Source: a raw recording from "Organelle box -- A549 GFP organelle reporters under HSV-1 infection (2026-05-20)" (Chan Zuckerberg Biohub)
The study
Live A549 human lung adenocarcinoma cells, each well carrying one GFP-tagged organelle marker, were left uninfected or infected with mCherry-tagged herpes simplex virus 1 (HSV-1) at MOI 3, and imaged on a spinning-disk confocal every 3 h.

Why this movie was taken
It is one of 9 uninfected control fields (well D2) for the MAP4 marker, for comparison with 16 infected fields (well C2). No virus was added here. Four panels show one field. Top left: GFP-MAP4, a marker for microtubules, maximum projection that may not span the whole cell depth. Top right: label-free phase, one plane. Bottom left: the virus's mCherry channel, one plane. Bottom right: Hoechst (DNA), one plane. 0.349 µm per pixel. Eight frames, at 0, 3, 6, 9, 12, 15, 18 and 21 h after virus was added to the infected wells; no clock is printed. Cells can move, divide or detach unseen between frames. Fluorescence is shown at fixed contrast with gamma 0.7, and the brightest parts can saturate. Bleaching, drift and focus are not corrected. Fields of one well may overlap and are not independent replicates. The field was not chosen for what it shows and may be uneventful.

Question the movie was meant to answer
Without virus, what happens over 21 h, if anything, to the MAP4 signal, the cells, their nuclei and the mCherry channel?

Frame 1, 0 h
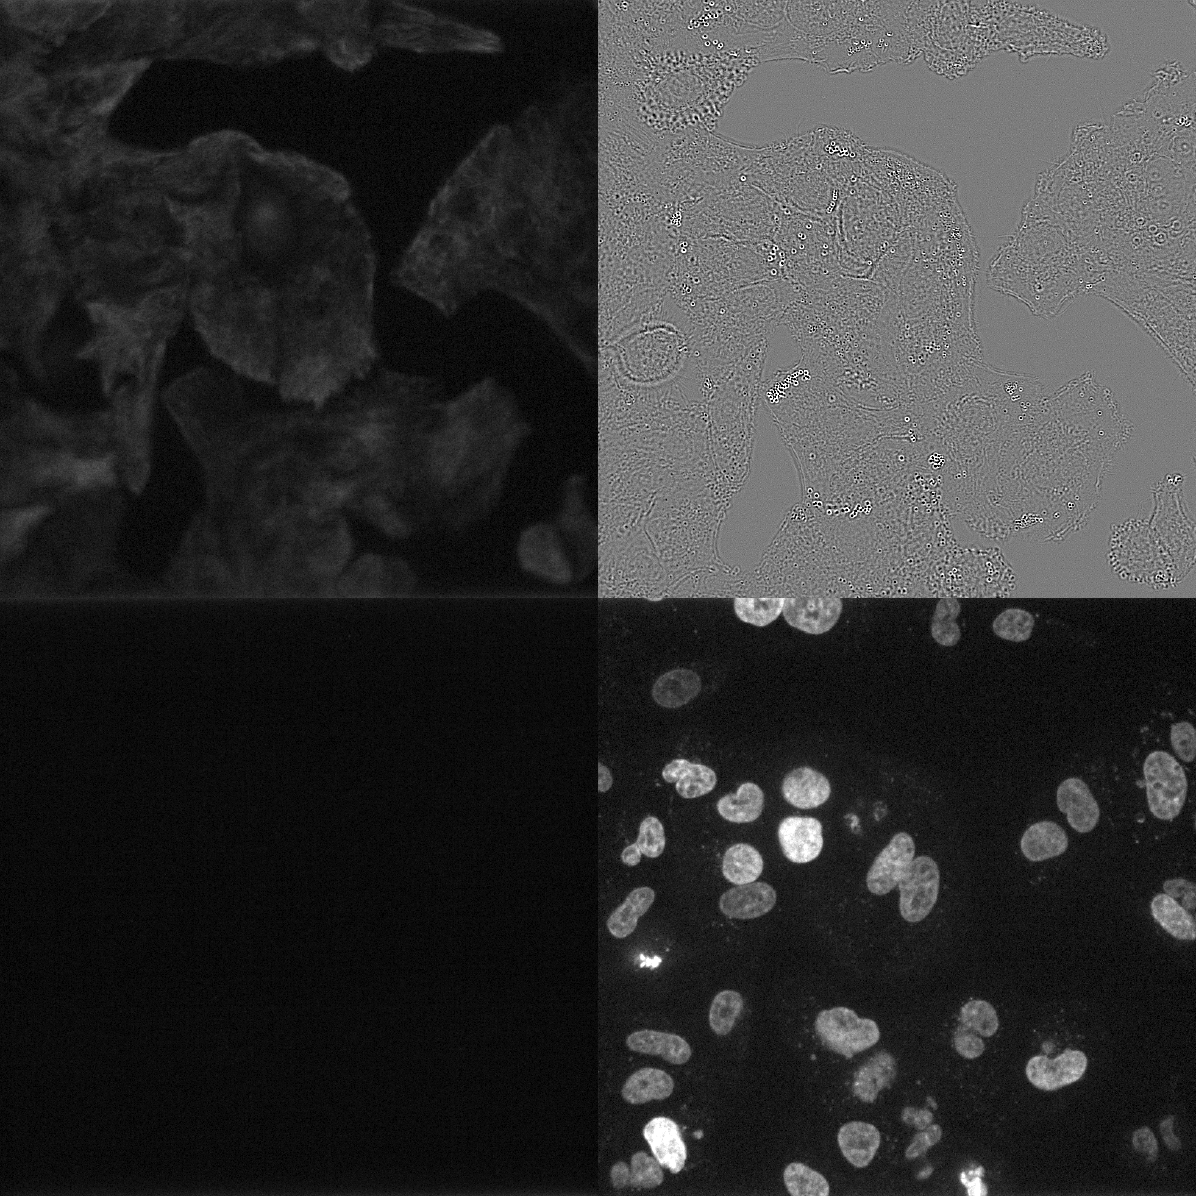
These A549 lung carcinoma cells each hold a microtubule network that shapes the cell, guides dynein and kinesin cargo, and is rebuilt into a spindle at division. MAP4 binds along microtubules and stabilises them, so GFP-MAP4 reports where the polymer is, plus any unbound protein. In other work, HSV-1 capsids ride microtubules to the nucleus and infection later disrupts the array. These virus-free cells show what time, growth and imaging do on their own.

The cells are well spread and adherent, in sheets separated by open substrate (just over a quarter of the field) into which they could migrate or grow. MAP4 is dim but fibrous in places and reaches the cell margins, as expected of an interphase array, although single microtubules are not resolved. Most nuclei have the textured chromatin of interphase. Several are lobed or accompanied by small DNA bodies, probably reflecting the chromosomal instability common in this line. Two cells have rounded up. One at the left holds compact, intensely stained chromatin. The other, in the central sheet, holds two small, faint clumps with the MAP4 haze brightest between them, so it is probably separating its chromosomes above the imaged plane. Another compact clump lies at the lower edge. All three could be mitotic, but early apoptosis is possible because no spindle is resolved. The mCherry channel shows only background, giving the baseline for cells without virus.

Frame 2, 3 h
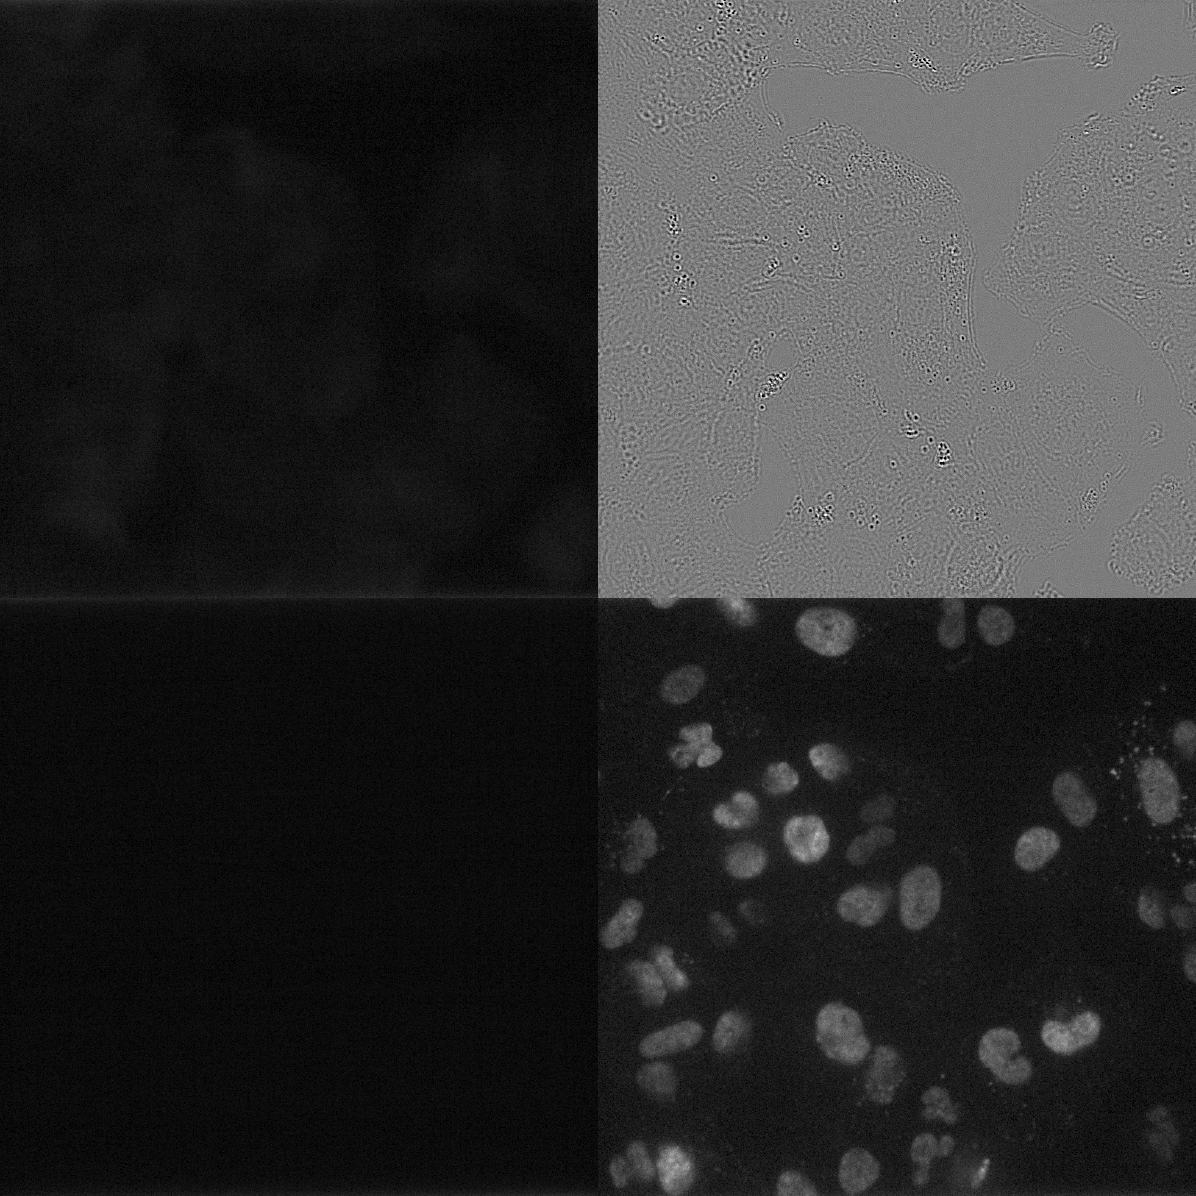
The cells keep dividing. The rounded cell at the left has lost its rounded outline in phase, and two elongated nuclei now lie side by side where its compact chromatin was; this favours mitosis over the early apoptosis I left open. The rounded cell in the central sheet is likewise gone, with two dim nuclei in place of its faint clumps, so it probably divided too. Two further nuclei have been replaced by pairs: the bright one at the top of the central cluster, and the oval one below that cluster. Both were in interphase at 0 h, so entry into mitosis, anaphase and nuclear reassembly all fell within the 3 h gap. The chromatin at the lower edge is still a compact streak, its fate unresolved. One lobed nucleus is now more deeply lobed, consistent with unstable nuclear shape.

GFP-MAP4 has fallen almost to background as a faint haze in every cell. Microtubule disassembly is an unlikely cause: it should release MAP4 into the cytoplasm rather than remove it, and the cells stay spread and attached. Nuclei are blurred and phase detail is weakened at the same time, which points to lost focus; bleaching alone would not blur them. MAP4 therefore cannot report on the network here. mCherry stays at background.

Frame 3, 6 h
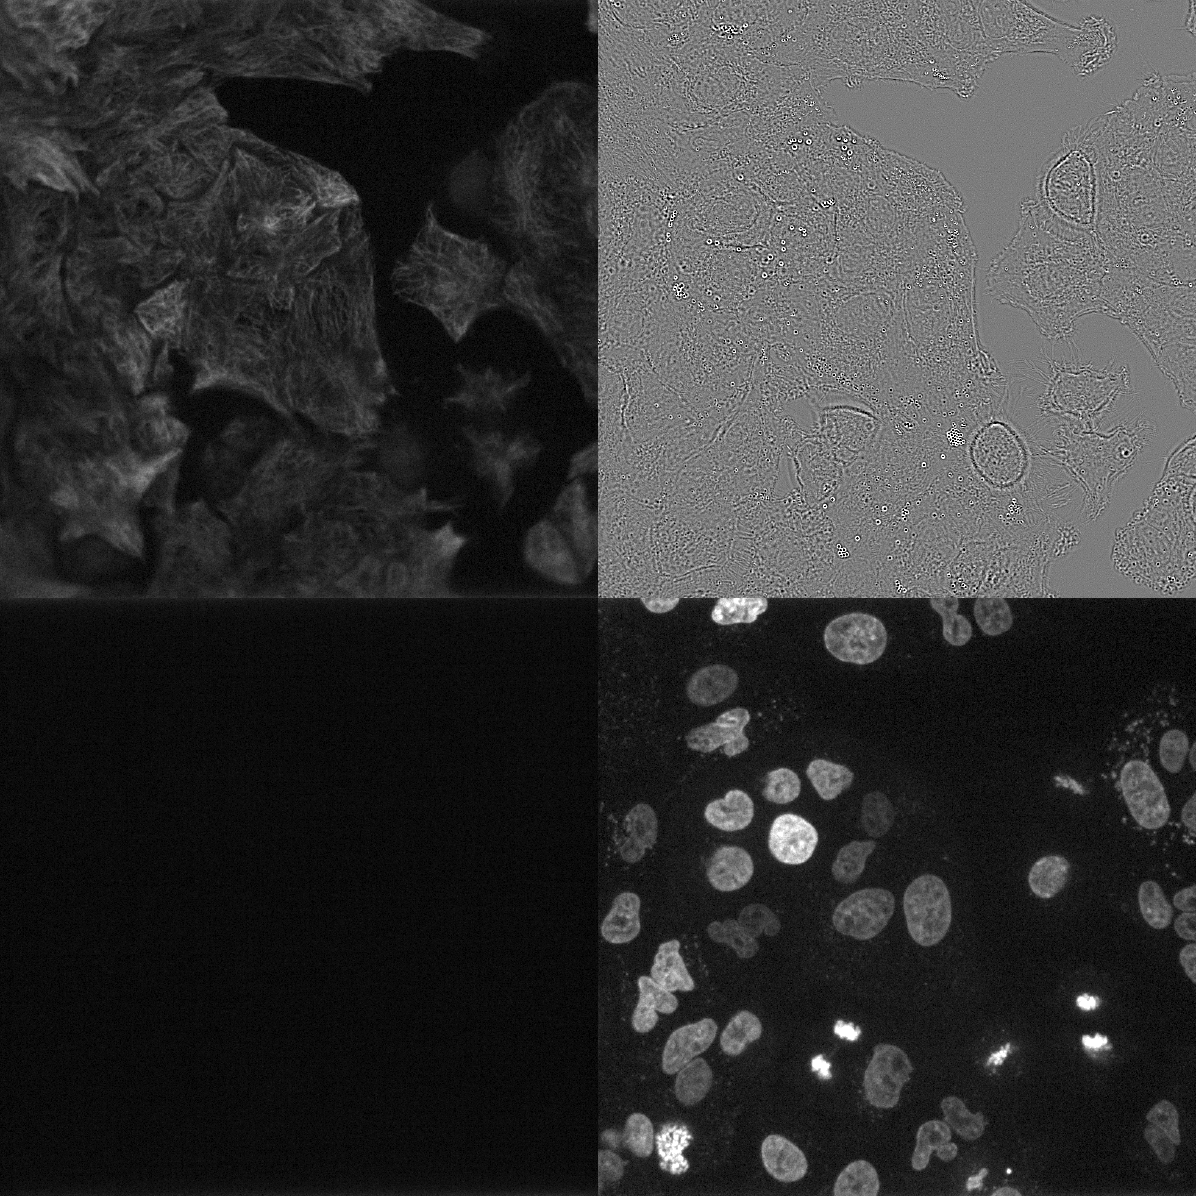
A cluster of cells has entered mitosis. Four nuclei that were interphase at 3 h have become two metaphase plates, each in a rounded cell, and two pairs of compact, separated chromatin masses in anaphase or telophase. One plate and one pair arose from lobed nuclei, so that shape did not block division. A fifth nucleus, at lower left, has condensed into coarse threads, suggesting prophase. The lower-edge clump is still compact after 6 h, so prolonged mitotic arrest or death is likelier than normal division, unless successive cells occupied that spot.

Interphase cells again show a dense fibrous MAP4 array reaching their margins, and chromatin is sharp, confirming that the 3 h loss was mainly focus. The right-hand telophase pair already forms two bodies with spiky, MAP4-positive edges, probably daughters respreading along retraction fibres. The rounded cells show only dim MAP4 haze; their spindles probably lie above the sharply imaged depth. mCherry remains background.

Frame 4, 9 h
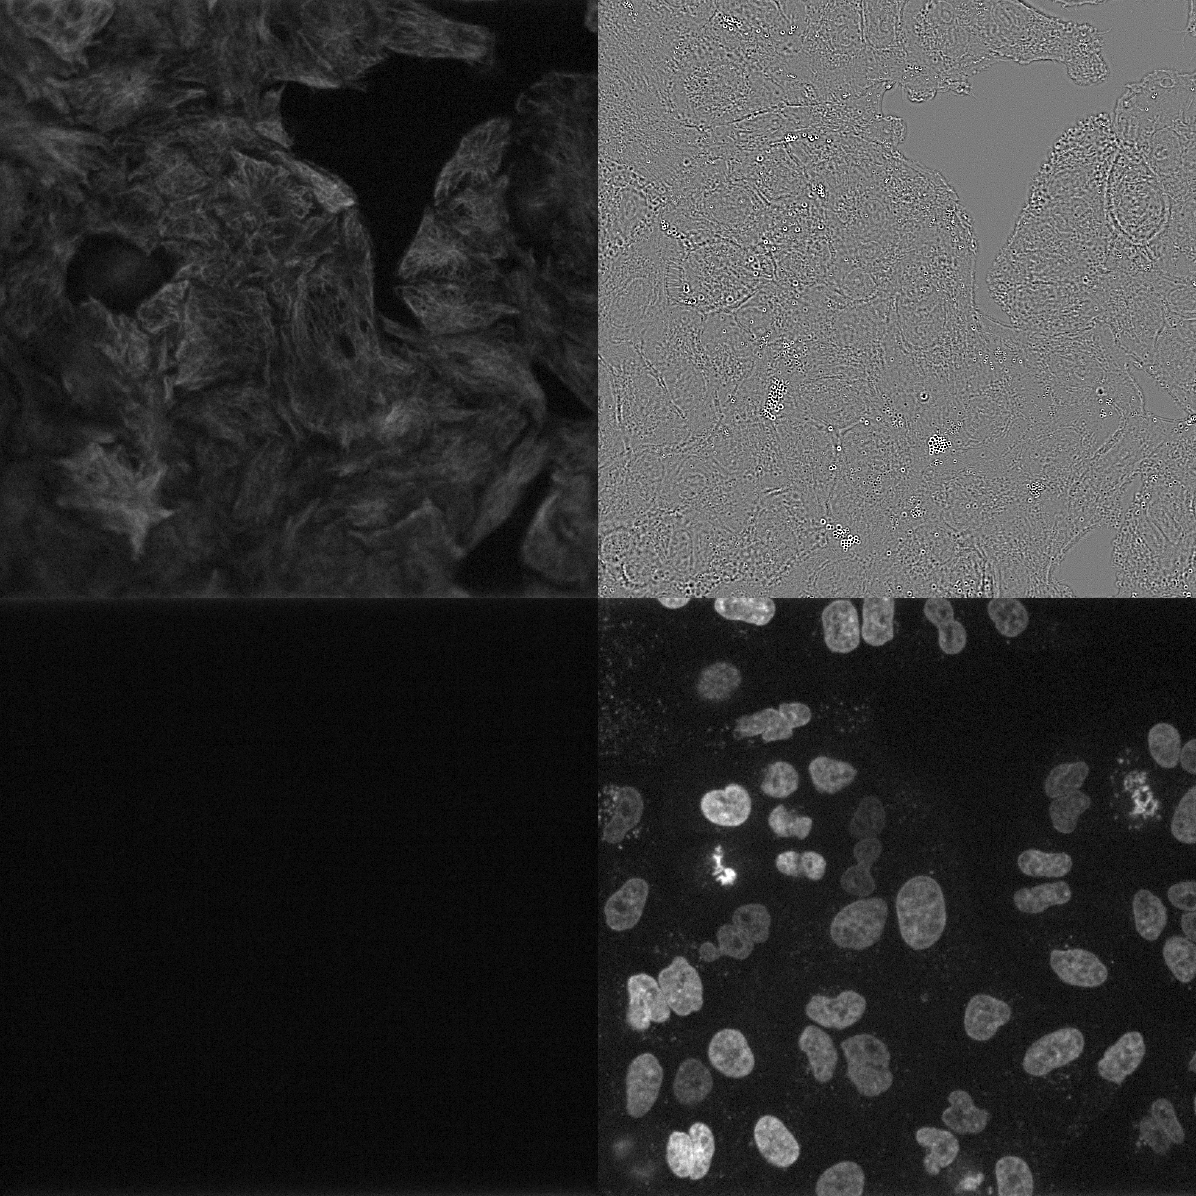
The mitotic cells finish dividing and their daughters rebuild interphase networks, while other cells enter mitosis. Both metaphase plates and both separated chromatin pairs have been replaced by smooth, decondensed nuclei, so chromosome segregation and nuclear reassembly fit within 3 h. Paired nuclei in place of the single nucleus at the top, the brightest central nucleus and the nucleus of the right-hand cell beside the gap suggest three more divisions unseen between frames. The prophase nucleus at lower left is now bright and deeply cleft: probably two touching daughters, though failed segregation is possible.

Two nuclei have newly condensed. The left one is an irregular clump in a rounded cell whose MAP4 is only haze, probably an uneven or tilted plate; the right one is thread-like, suggesting prophase or prometaphase. The lower-edge clump persists, still favouring arrest or death.

Fibrous MAP4 now fills much of the lower gap, where the daughters have respread and joined the sheets. mCherry stays at background.

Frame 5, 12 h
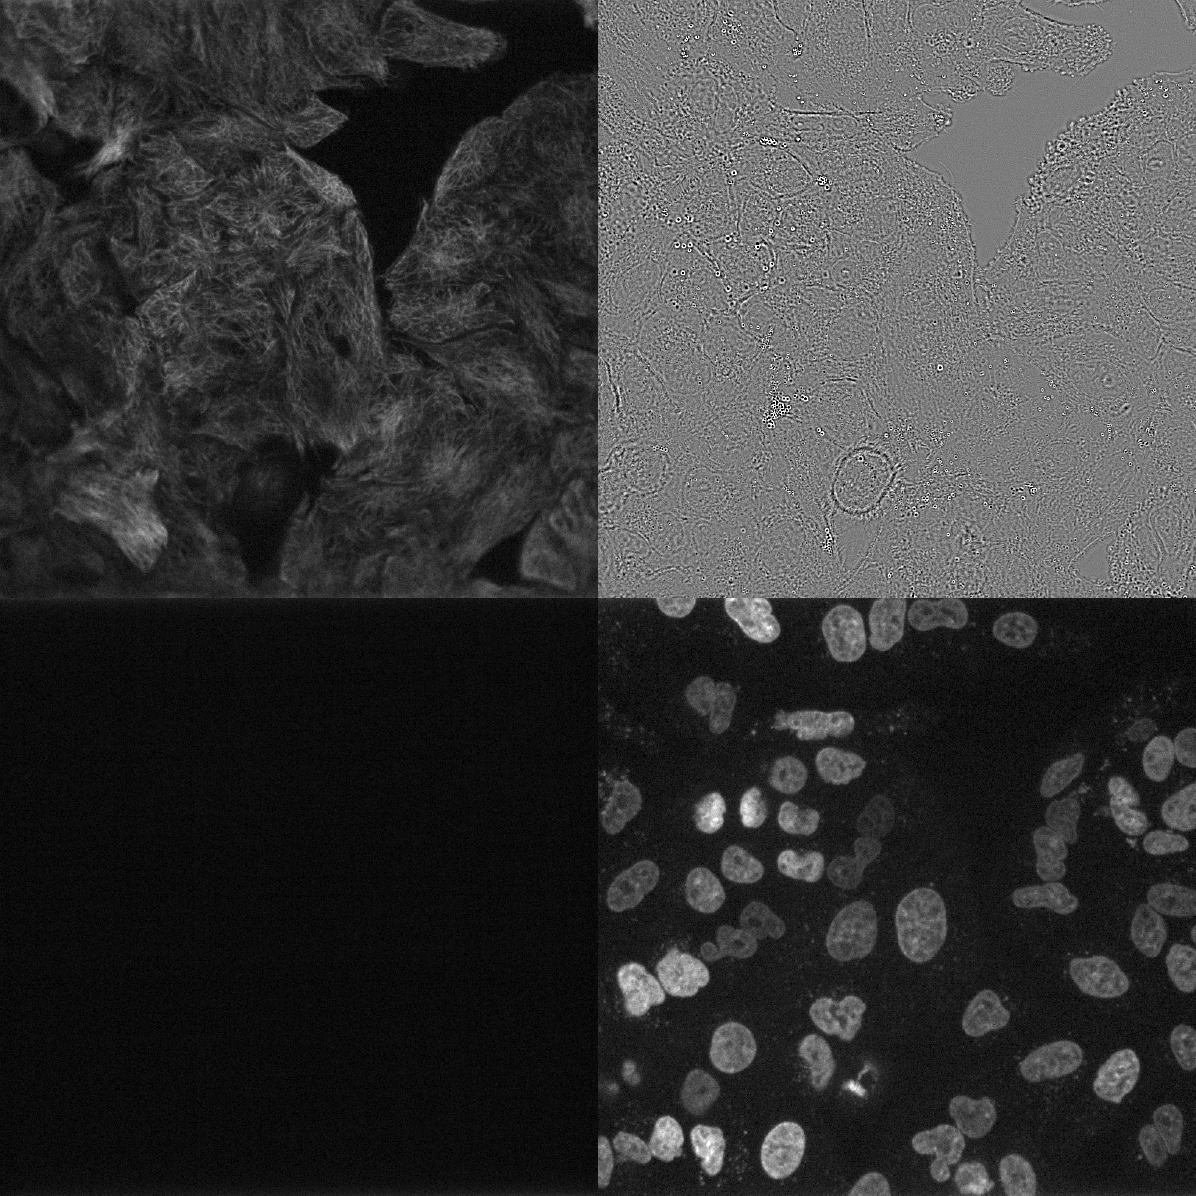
The population keeps cycling, and cells condensed at 9 h have reformed interphase nuclei. The rounded left cell's irregular clump is replaced by two smooth nuclei, so it was a productive mitosis despite its uneven shape. Just above, the bright nucleus has become two small, compact ones, probably newly separated daughters, and the dim single nucleus in the upper left has become an overlapping pair. The cleft lower-left nucleus is now two separate bodies, favouring touching daughters over failed segregation. The thread-like right-hand chromatin has decondensed into a lobed nucleus beside another nucleus and small DNA specks; its segregation remains uncertain.

Two cells are now rounded. A lobed lower-central nucleus has condensed into a plate with a trailing strand, suggesting metaphase with unaligned chromosomes; its cell has exposed substrate, and its MAP4 is again only haze. At the left margin, an oval nucleus is replaced by two small, faint, blurred bodies inside a rounded phase outline, probably chromosomes separating above the imaged plane. Fibrous MAP4 refills both earlier rounded-cell sites, as respreading daughters rebuild interphase arrays. The right-hand gaps shrink, although a small new one has opened in the upper-left sheet. The lower-edge clump is now broader and textured like a nucleus, weakening my inference of arrest or death. mCherry stays at background.

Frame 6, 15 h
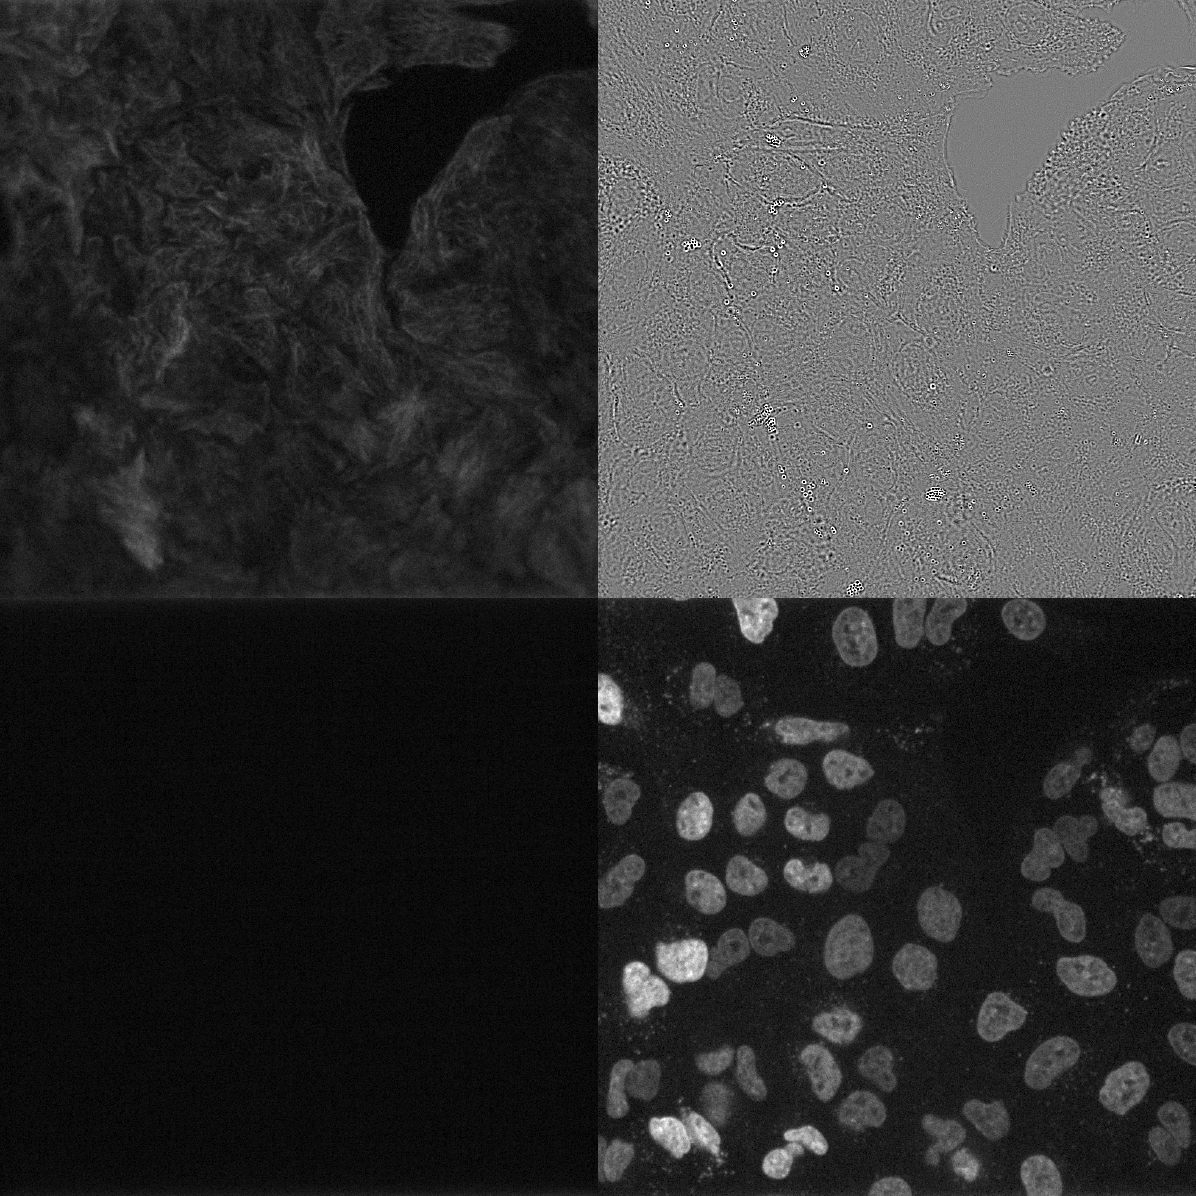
The sheet keeps growing by division, and no condensed mitotic figure remains at this time point. The lower-central plate with its trailing strand is replaced by two separate interphase nuclei, and its rounded cell has flattened, so the stray chromatin probably did not prevent segregation. The faint bodies in the rounded cell at the left margin have given way to two nuclei, so that cell also divided. Three single nuclei, the large oval one in the central sheet, a round one at lower left and one near the lower edge, now have pairs in their places, suggesting divisions completed between frames. The pair near the lower edge still has a small DNA body between its two nuclei, touching both. It could be a lagging chromosome, a micronucleus or a chromatin bridge, so accurate segregation is doubtful there. The small compact pair at left has decondensed, the left nucleus most clearly enlarging, as expected of daughters re-entering interphase.

Cells have spread into the lower-right gap, the upper-left gap and the site of the rounded cell, and the upper gap has narrowed. GFP-MAP4 is dimmer and softer, most strongly in the lower sheet, yet fibres persist in the upper centre and cells stay spread, so microtubule loss is unlikely. The nuclei remain sharp in their own plane, so any focus error is confined to the MAP4 projection; bleaching or thicker, more crowded cells could also contribute. mCherry stays at background.

